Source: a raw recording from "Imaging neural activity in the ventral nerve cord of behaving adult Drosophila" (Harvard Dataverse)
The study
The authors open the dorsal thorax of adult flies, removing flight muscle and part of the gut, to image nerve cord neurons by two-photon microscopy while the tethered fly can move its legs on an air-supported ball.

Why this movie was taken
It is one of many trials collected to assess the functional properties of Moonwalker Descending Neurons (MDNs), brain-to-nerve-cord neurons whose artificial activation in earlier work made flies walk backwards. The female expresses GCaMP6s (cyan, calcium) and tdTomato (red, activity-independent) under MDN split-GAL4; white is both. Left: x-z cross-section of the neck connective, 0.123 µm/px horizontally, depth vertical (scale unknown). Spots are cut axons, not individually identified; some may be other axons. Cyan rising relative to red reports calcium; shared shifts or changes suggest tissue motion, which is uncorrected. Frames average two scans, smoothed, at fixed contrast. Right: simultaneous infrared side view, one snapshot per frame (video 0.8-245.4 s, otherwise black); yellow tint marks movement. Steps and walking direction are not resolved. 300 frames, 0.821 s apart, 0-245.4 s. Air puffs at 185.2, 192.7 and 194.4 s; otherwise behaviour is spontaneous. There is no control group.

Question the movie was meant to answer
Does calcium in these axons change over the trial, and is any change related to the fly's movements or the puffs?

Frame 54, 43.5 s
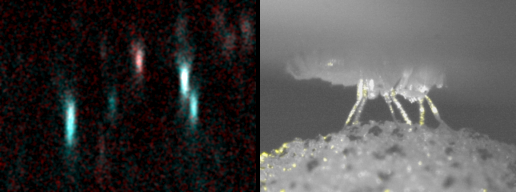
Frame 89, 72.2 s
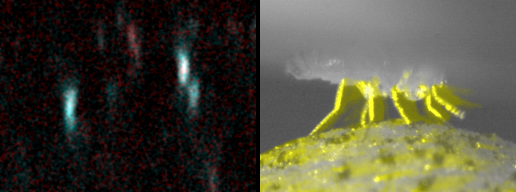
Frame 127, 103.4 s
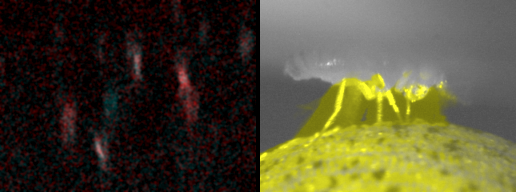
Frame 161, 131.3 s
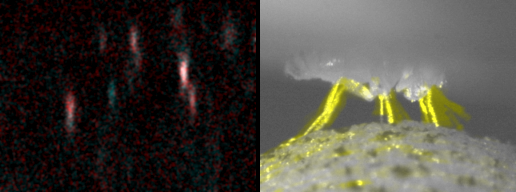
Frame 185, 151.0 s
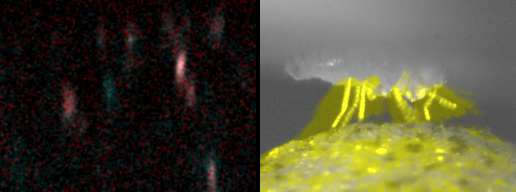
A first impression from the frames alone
Leg posture separates high-calcium from silent stops: legs folded under the body when high, knees extended outward when silent. Seen: in the strong stop (43.5-69.8 s) and at the start of the fourth bout (133.0 s), the legs at the end opposite the air-sweeping legs stand compact, with the upper segment folded near vertical under the body. In the silent stops (168.3, 202.7, 245.4 s) the same legs have the knee pushed outward. Within the fourth bout the fly moves from the compact stance (133.0 s) to a wide one (held by 139.5 s), and GCaMP6s falls from about 139 s while that wide stance is held. The notes treat the stops as similar and leave the gate open. Inference: the axons may report or maintain a particular loaded or withdrawn stance, or leg proprioceptive feedback may reach their brain inputs. This is not a rule for moving frames: the legs are also compact at 17.2 s with low calcium, and extended at 7.4-9.8 s with rising or high calcium. There are only five stops, and time in the trial is confounded with posture.

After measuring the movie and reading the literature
Standing leg pose does not predict axon calcium
In this recording three nerve fibres were bright whenever a standing fly held one pair of legs tucked in, but that came from only two stops, and in another recording of the same fly two of three tucked-leg stops were dark, so this pose is not a reliable sign of activity.

The test this idea most needed came out against it. In the main movie the link between stance and calcium in near-still frames is no stronger than when the traces are shifted in time (p = 0.65), and over 11 stops in two trials of this fly there is none (rho -0.21 to -0.24, p 0.48-0.54). Tests of cause, such as imposing a posture, cannot be run here.

What is seen: three axons, read as probable moonwalker descending neurons, are bright in some stops and dark in others. The calcium-to-red ratio of the outer axon is about 2 in the first long stop and 0.34-0.36 in three silent stops, and unsaturated pixels alone show it. Red also rises a little in bright stops, by far less. With the legs at one end tucked in, 35 of 35 near-still frames are bright, but these come from two stops. With them out, 13 are bright, 1 middle and 13 dark.

Timing does not favour stance as the cause. Both rises begin while the legs still move. In the fourth bout the fly widens its stance by frame 167, yet the ratio stays at its peak to frame 169, then more than halves while the pose index is fixed. In one stop of the sister trial calcium more than doubles over frames 128-135 while the legs barely change.

In that trial of the same fly (1249), two of three tucked-leg stops are silent and three of three wide stops are bright. That opposite trend should not be read as a rule either: it is borderline (p = 0.033-0.058), and part of it is calcium carried in from before the stop. Against my reading, fly3 leans the first reader's way (rho 0.31, p = 0.18); fly2 gives no stable sign. Both often sweep a leg in the air, so they test the idea poorly.

What sets calcium during stops is untested. Ball creep slows with calcium in the fourth bout but does not sort the other stops; prior movement does not either. Time in the trial fits this movie only.

The nearest paper is the source, which reports MDN activity with brief backward walking and ties leg push-down to dMANs; no MDN stance relation was found in the passages read. MDN targets flex hindlegs and a few descending neurons encode resting, so the idea was reasonable. One side view and single snapshots could hide a load or joint effect, which I keep at about 6%. The claim is limited to this fly, 11 stops and a one-view index.

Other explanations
Rivals 2 and 3 can coexist with the main explanation, so figures do not sum to one.
1. Stance or leg-proprioceptive coding by these axons (first reader): predicts the same sign in both trials and steady calcium under a held pose; neither is seen. About 7%, in a form using load or a joint not visible here. Slow adaptation of a sensory signal could explain a fall under a held pose but less easily a rise.
2. Drive for backward walking, as the paper reports, outlasting movement in some stops: ball creep slows with calcium in bout four, but a silent stop (247-251) creeps the same way by 4.5 px and a high stop (1249 frames 254-261) the opposite way by 4.5 px. About 30%; walking direction is not resolved.
3. Time in trial or state: silent stops in the main movie all fall after 160 s, but 1249 interleaves low and high stops. About 40% as the reason for the main movie's split.
4. Vigour in the previous 10 s: 0.36 before the first long stop versus 0.23-0.29 before silent stops, but 1249 has a low stop after 0.37 and high stops after 0.20. Not sufficient.
5. Motion, focus or saturation artefact as the source of the calcium difference: under 3%.

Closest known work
Nearest: PMC6197219 (opened, passages): same data; MDN calcium with backward walking, dMAN with leg push-down. No posture split of stops in passages read. Since the rule fails here, nothing is left as new beyond a negative check.
PMC7710706 (opened, passages): MDN targets drive hindleg tibia flexion and leg lifting; concerns activation and stepping, not standing pose.
PMC9605690 (opened, passages): a few descending neurons encode resting, speculated to sustain posture; not shown there to be MDNs.
PMC7752136 (abstract only): nerve-cord neurons encode femur-tibia angle; not descending axons.
PMC11446846 (abstract only): halting mechanisms; no MDN posture in the part seen.

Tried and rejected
Posture as predictor (chance level in main and over 11 stops; opposite borderline trend in 1249; weak same-direction trend in fly3). Prior movement and ball creep as predictors (inconsistent). Saturation and red-channel change (too small). Simple indicator decay after leaving the compact stance (about 9 s versus 2.3-4.4 s). Last 29 frames of 1249 excluded, no behaviour video. Projection or averaging: the left panel averages two scans and the right is one snapshot per frame with one side view, so small leg shifts and the far-side legs can be missed, and the index can mix near and far legs. This cannot create the calcium difference but can blur or create a posture difference. Cannot be run here: joint angles from full-rate video, imposed posture, proprioceptor loss.

